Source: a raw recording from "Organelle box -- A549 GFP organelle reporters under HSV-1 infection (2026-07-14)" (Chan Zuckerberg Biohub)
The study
Live A549 human lung adenocarcinoma cells, each well carrying one GFP-tagged organelle marker, are left uninfected or given mCherry-tagged herpes simplex virus 1 (HSV-1) at MOI 3 and imaged on a spinning-disk confocal every 3 h.

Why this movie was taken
It is one of 32 infected fields (wells C2, D2) for this marker, with 18 uninfected fields (A2, B2) as controls; nobody chose it for what it shows. This field is in infected well C2. Top left: GFP-tagged EDC4, listed as a P-body marker, but the name is doubtful: the pattern matches ATG101 (autophagosome formation sites) on other plates, so lines may have been swapped. Top right: label-free phase, one plane. Bottom left: viral mCherry, which fills infected cells, one plane. Bottom right: Hoechst (DNA), one plane. Seven frames, at 0, 3, 6, 9, 12, 15 and 18 h after virus addition; 0.351 µm per pixel. GFP is a maximum projection that may not span the cells' full depth. Fluorescence is reduced in size, with gamma 0.7 and fixed contrast; bright parts can saturate. No correction for bleaching, drift or focus. Cells can move, divide or detach unseen between frames.

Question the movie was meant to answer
Do the GFP pattern, cell shape, nuclei and viral mCherry change over 18 h after virus is added, and if so when and in which cells?

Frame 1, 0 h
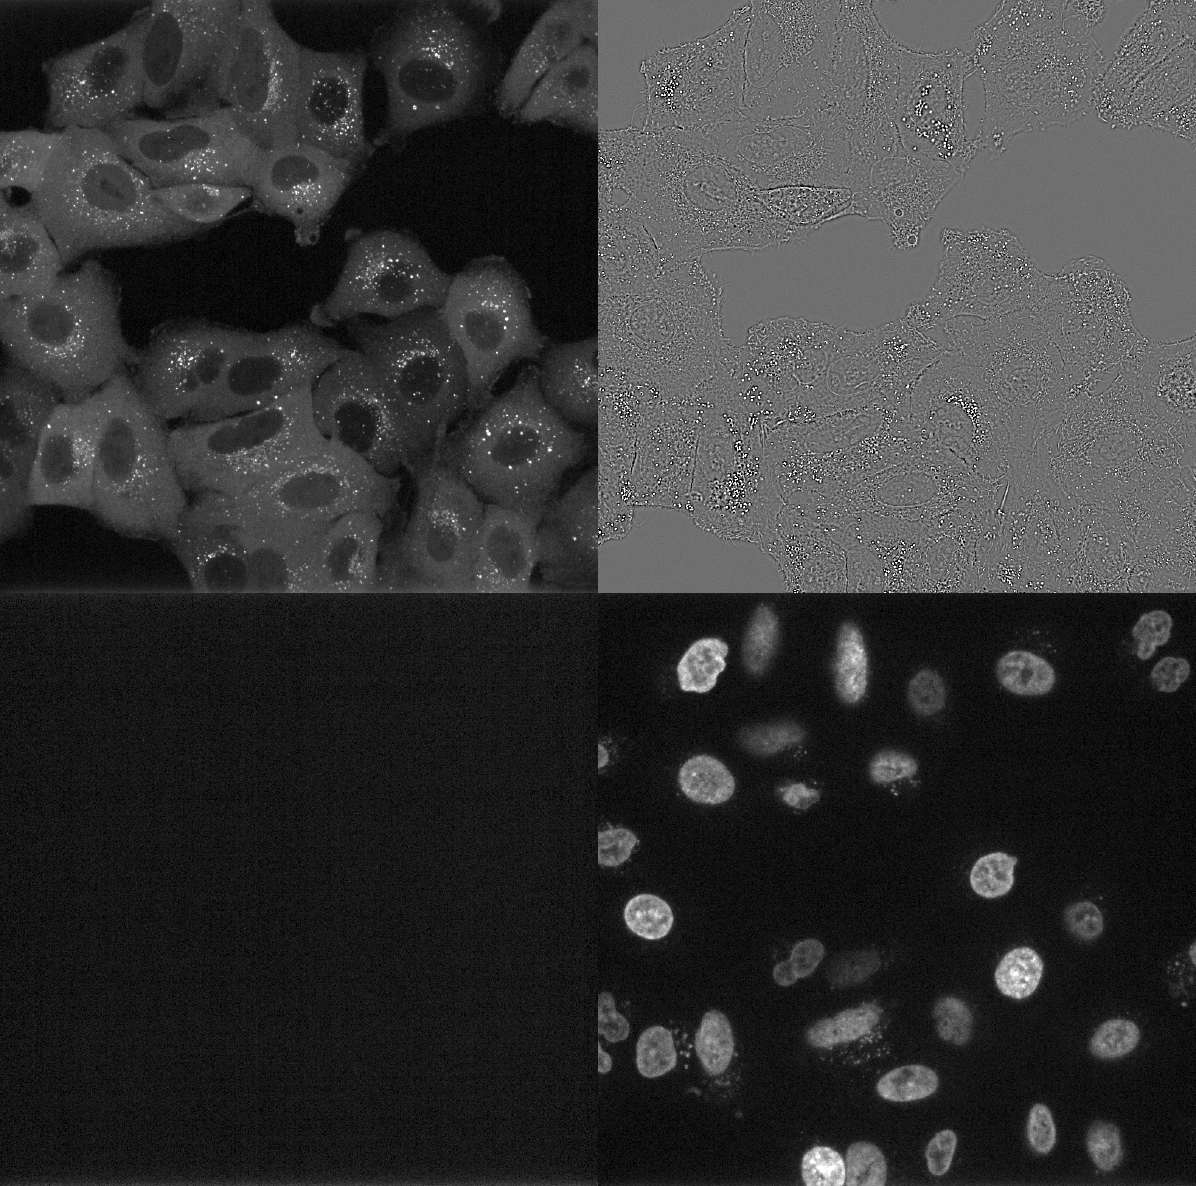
These A549 cells are flat lung epithelial cells joined in patches, with spread lamellae bordering the open gaps. Their GFP-tagged protein is spread through the cytosol, largely excluded from the nuclei, and concentrated in many puncta, often clustered beside the nucleus. If the tag is on EDC4, a scaffold of the mRNA-decapping machinery, these are P-bodies, where untranslated mRNA and decay factors condense. If it is on ATG101, part of the ULK1 kinase complex, they mark sites where autophagosomes start. Dozens of small juxtanuclear dots in some cells and fewer, larger ones in others do not settle which.

HSV-1 could disturb either system: in other work its vhs nuclease destroys mRNA and its ICP34.5 protein blocks Beclin-1-dependent autophagy. The virus delivers its DNA into the nucleus and replicates there, so nuclei may change too.

At 0 h the cells show no sign of infection. None has mCherry above background, as expected before viral genes are expressed; entering particles could be present but undetected. Nuclei are mostly oval with textured interphase chromatin, a few lobed. Cells already differ in GFP level, puncta and refractile granules, so each is best compared with its own starting state. Hoechst specks outside some nuclei are probably dye trapped in vesicles.

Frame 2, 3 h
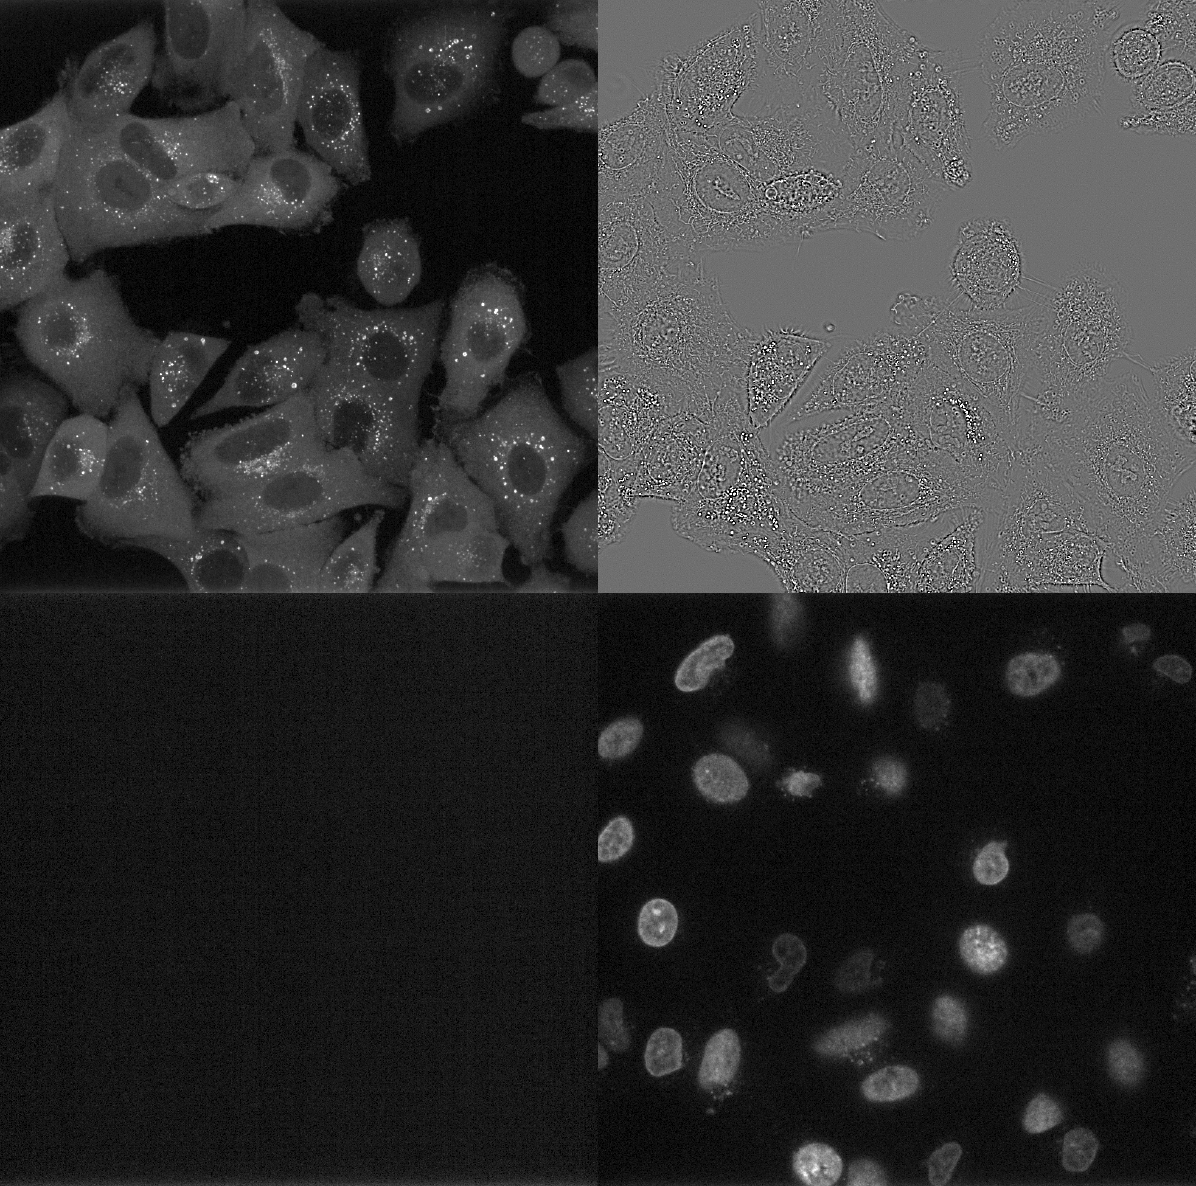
Some cells are losing their spread adhesion before any viral mCherry is detectable, while most stay flat. A cell at the edge of the central gap has drawn in its lamella and rounded up, leaving thin, probably still-adherent strands toward its neighbour. Its intact, uncondensed nucleus argues against mitosis. The cell with the two-lobed nucleus has shrunk to a compact wedge and parted from its neighbours, and cells at the upper-right edge have also rounded.

Two uninfected fields gained cell cover over the same interval (71 to 80% and 54 to 65%), whereas this one slipped from 69 to 65%, so virus is a likelier cause than ordinary migration or handling stress. Incoming tegument proteins and immediate-early genes can act on actin or adhesion before a reporter becomes visible.

The two-lobed nucleus has lost about half its Hoechst signal and its interior is now emptier than its edge, slightly beyond any nucleus measured in those uninfected fields, so viral chromatin remodelling has probably begun there. Other nuclei are only dimmer or smoother, and nuclei in an uninfected field dim at this step too, so focus or dye change could explain them.

The GFP-tagged protein keeps its cytosolic pool and perinuclear puncta, including in contracted cells, so there is no general loss of these structures.

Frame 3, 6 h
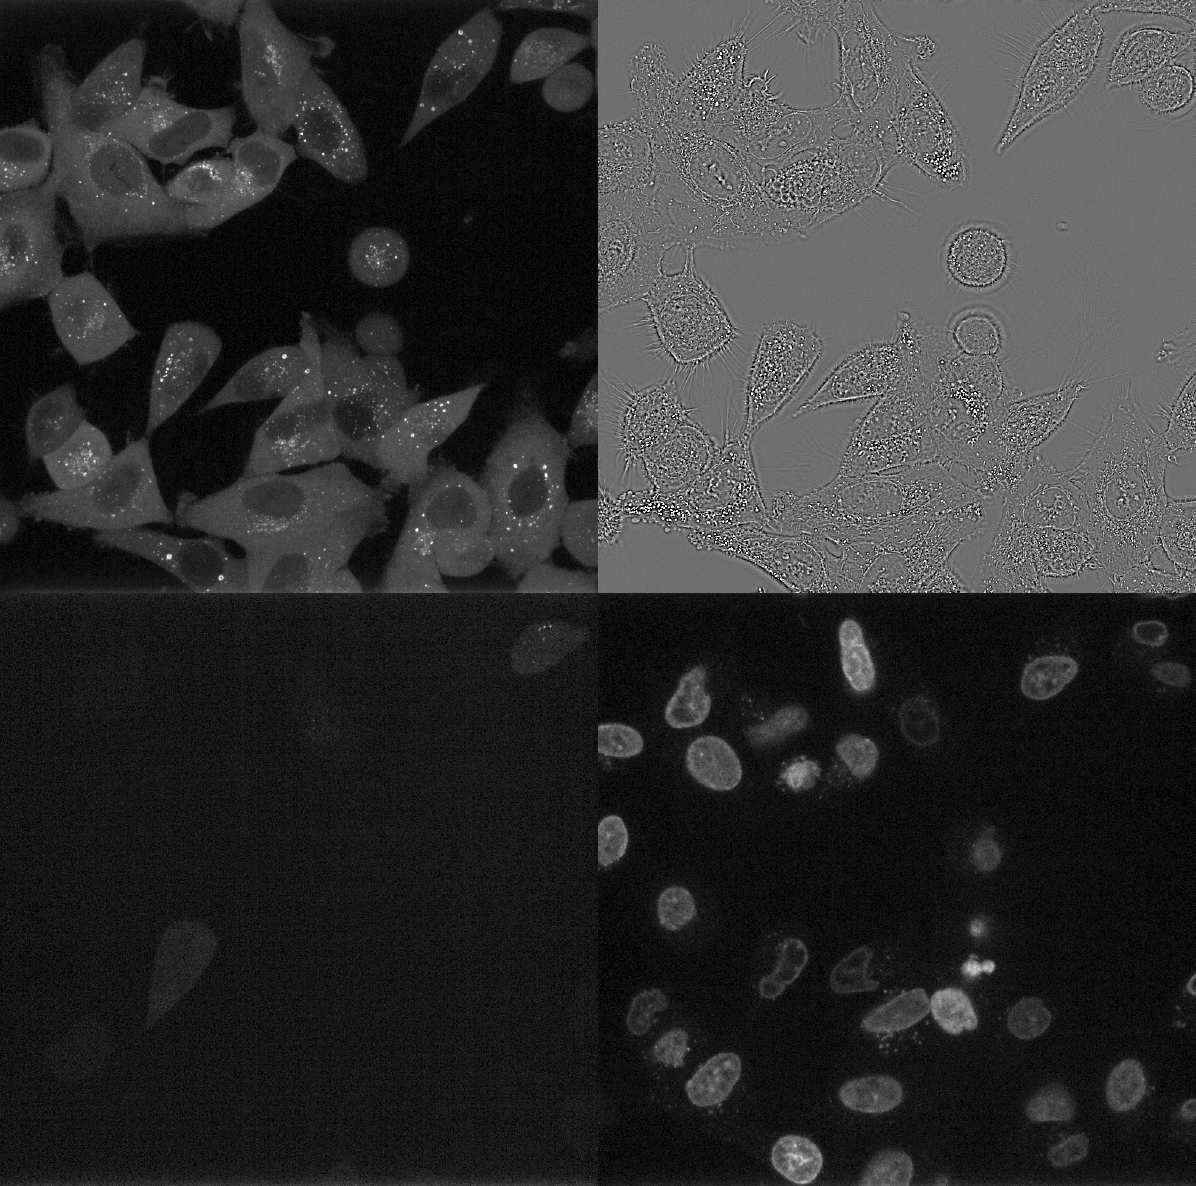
Infection is now visible in about seven cells. Viral mCherry is clearest in the shrunken cell with the two-lobed nucleus and in one of the contracted upper-right cells, with weaker traces in about five others. It already gathers locally: the upper-right cell has several small foci over its nucleus, and in the lower cell of the upper pair the trace is strongest over the nucleus. In both clear cases Hoechst is confined to a rim around a dark nuclear interior. In other work, growing HSV-1 replication compartments push host chromatin to the envelope this way (PMC6832731), so viral DNA synthesis has probably begun. Another nucleus has a rim without clear mCherry, so the reporter may lag.

Retraction has spread to mCherry-negative cells, which leave fine retraction fibres and wider gaps; cell cover has dropped from 65 to 47% of the field. The cell rounded at 3 h is now a sphere without mCherry, so its cause stays open. Beside it, condensed Hoechst fragments lie in and next to a small round body with a smooth outline. A neighbour may be dying, but a live, rounded cell with compacted chromatin is also possible.

GFP puncta persist in the mCherry-positive cells, so early infection has not dissolved them.

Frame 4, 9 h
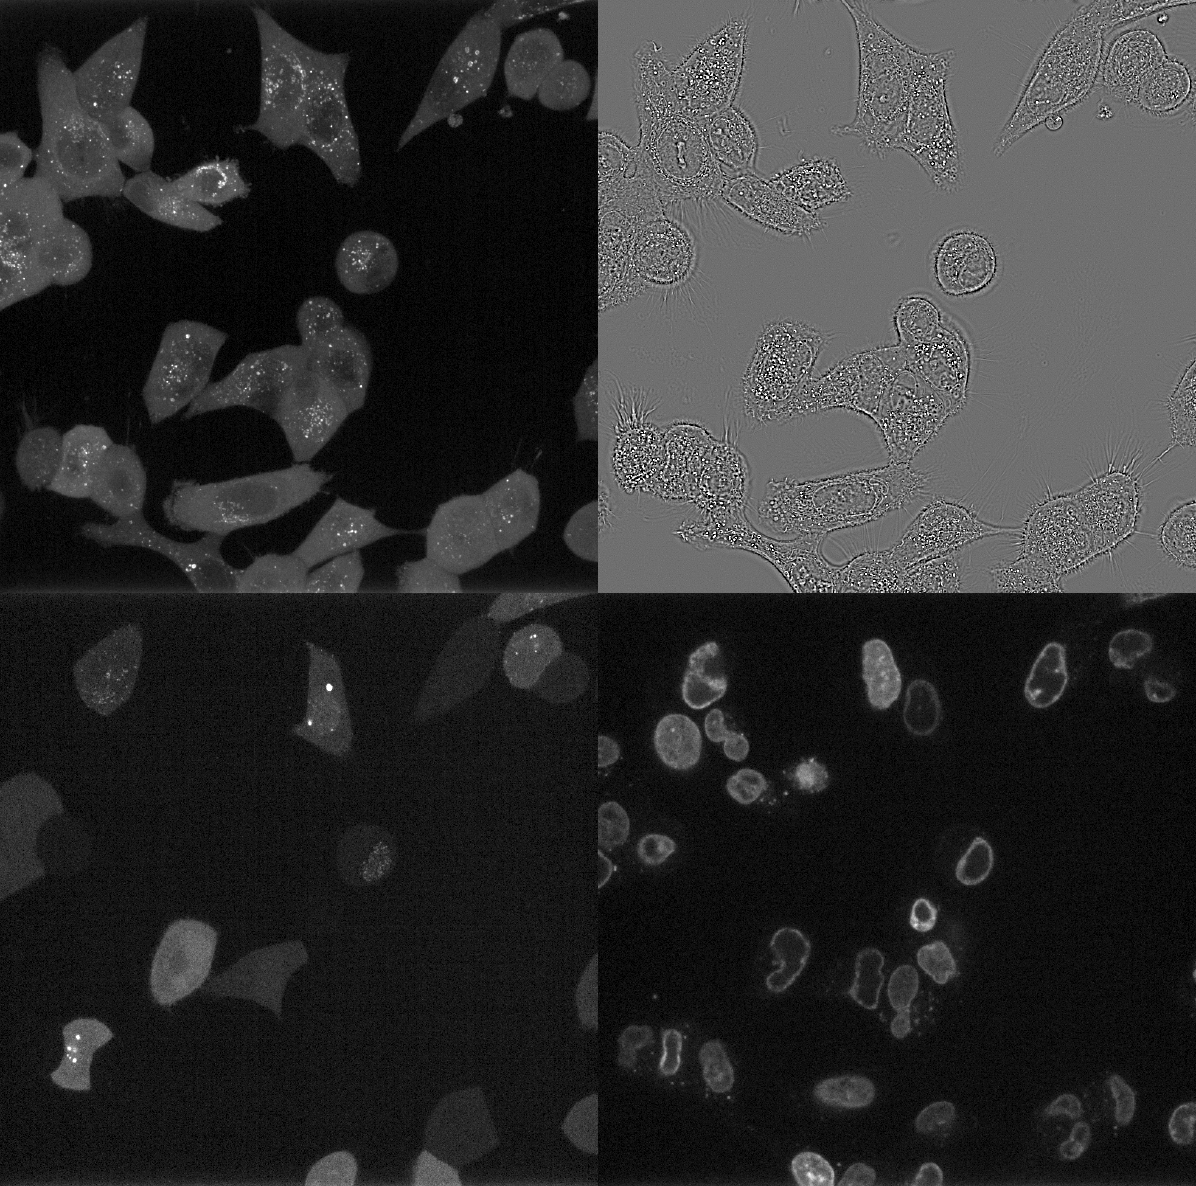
Viral gene expression has spread to at least a dozen cells, and chromatin remodelling now precedes the reporter in an order that can be followed. The cell beside the two-lobed one, whose nucleus was already a Hoechst rim at 6 h without clear mCherry, is now mCherry-positive, so the reporter does lag. The two-lobed nucleus has swollen around its emptied interior, from about 200 µm² at 3 h to 260 µm², as expected if replication compartments are growing. The sphere now has mCherry and a rimmed nucleus, so its earlier rounding was probably an early effect of infection.

In the sphere and several other cells, mCherry also forms puncta over the nucleus. These could be viral assembly sites if the tag is on a structural protein, or aggregates; the fusion is not stated.

The patches have split into compact clusters trailing retraction fibres, and cells now cover only a third of the field, but a flatter mCherry-negative cell keeps a textured nucleus. A small round cell on top of the central cluster has a compact, bright Hoechst ring and at most a trace of mCherry. It may be the round body seen beside Hoechst fragments at 6 h; if so, that cell had not died.

GFP puncta persist even in strongly mCherry-positive cells. One mCherry-negative cell, already compact and granular at 0 h, gathers GFP in a bright juxtanuclear arc, perhaps from stress.

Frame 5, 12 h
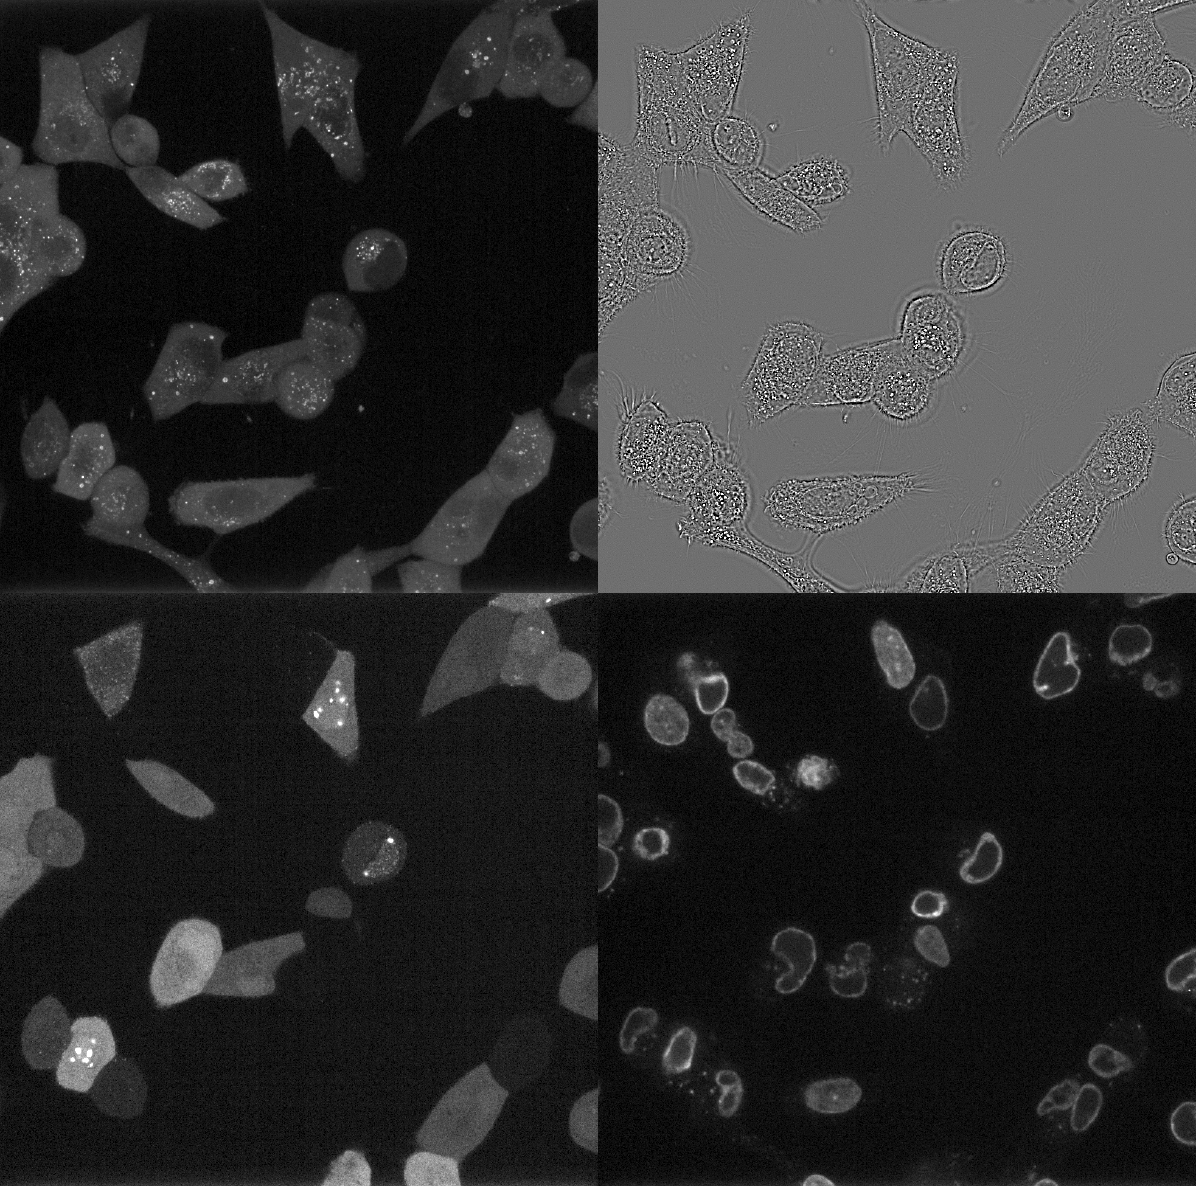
Infection is moving into its later phase: viral protein is accumulating in cells already positive and appearing in new ones. The spindle cell beside the GFP-arc cell has turned mCherry-positive as its nucleus became a Hoechst rim, and the small round cell on top of the central cluster is now clearly positive, so it is alive enough to make viral protein. In the sphere, fine mCherry puncta fill the kidney-shaped, GFP-excluding nucleus, with two bright foci at its margin. Other strong expressers gain more and larger foci, whereas the upper-left cell's puncta now lie across the cytoplasm. A tagged capsid protein assembling in nuclei and then leaving could explain this, but aggregation remains possible: some fluorescent VP26 fusions clump in nuclei (PMC3432071).

Retraction is not one-way: an upper-right infected cell has flattened again and a lower-right one has elongated, while two cells in the central cluster have rounded.

GFP puncta persist, but thin out in both a strongly infected cell and the flat upper-left cell, whose mCherry is at most marginal, so this need not be viral. That flat cell and two others keep textured nuclei, so they are probably uninfected or at an earlier stage. One of them, the textured-nucleus cell of the upper pair, shows a trace of mCherry with a few puncta.

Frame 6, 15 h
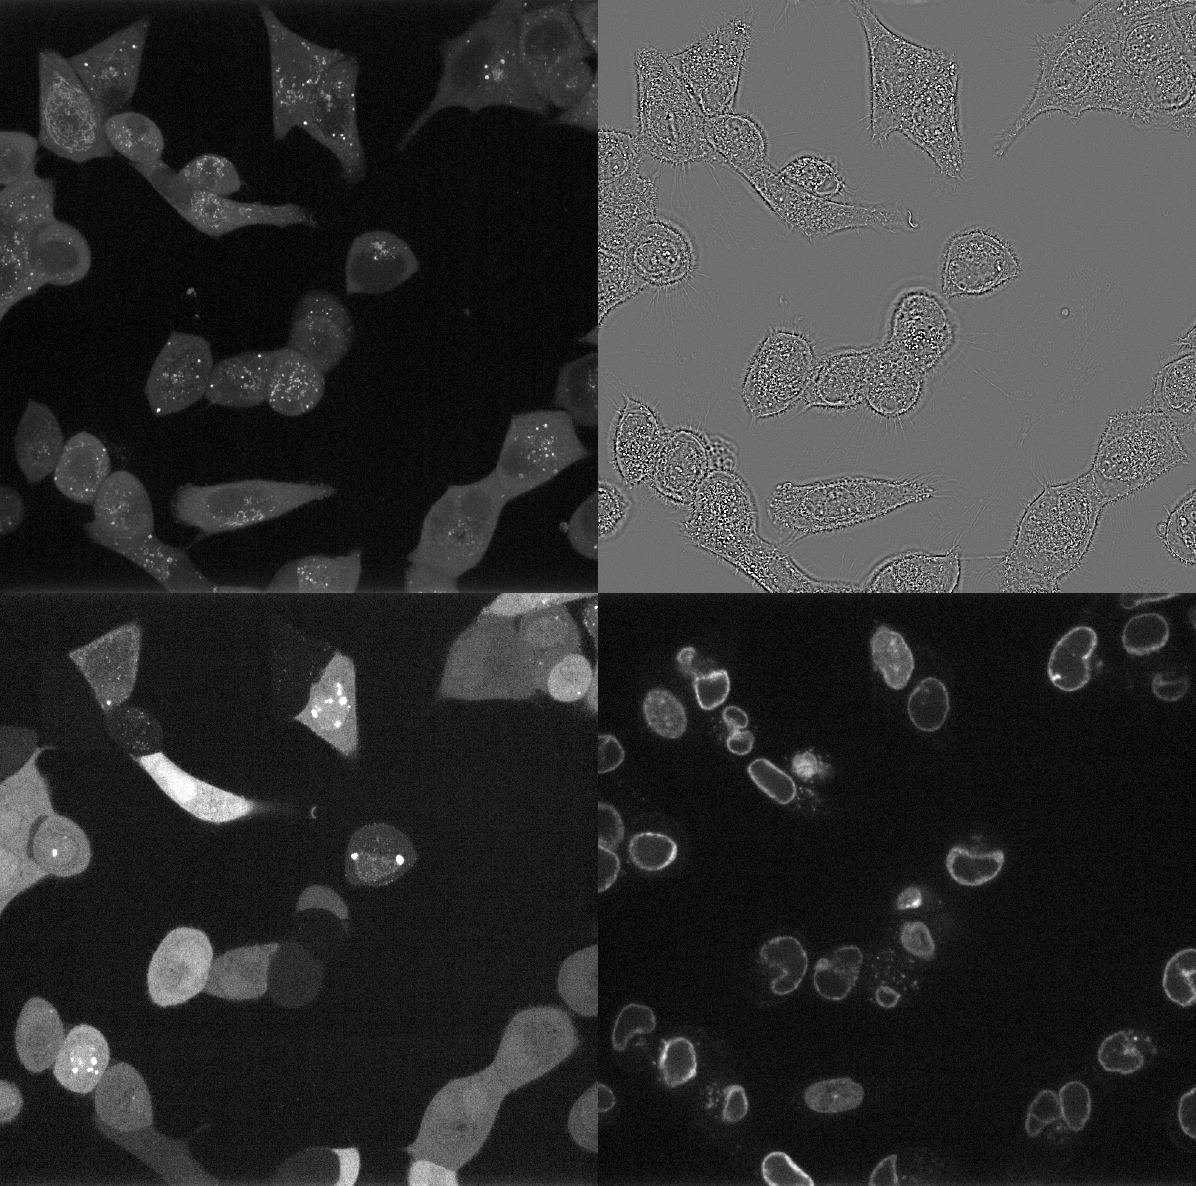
Infection keeps recruiting cells and, in some, viral protein accumulates fast. The spindle cell, weakly positive at 12 h, is now among the brightest, with mCherry strongest over its nucleus, and has extended a long process, so high viral expression does not prevent spreading. The barely positive lower-right cell has brightened about tenfold, and several negative ones, including a round cell in the central cluster, now express mCherry. The former sphere has partly re-spread; its two foci have grown and fine puncta now also lie near its edge, consistent with capsid export or with aggregation.

The textured-nucleus cell of the upper pair now has faint mCherry throughout as well as puncta, about three times its 12 h trace, so it is probably making viral protein and a Hoechst rim need not come first; some puncta could be particles from its infected neighbour.

The flat upper-left cell changes most in GFP: a wavy perinuclear network replaces its sparse puncta. Its nucleus stays textured, but low mCherry now outlines the cell just above background, so it may be entering infection. The tagged protein may have moved onto membranes or filaments, but a viral cause is unproven. Other cells keep puncta.

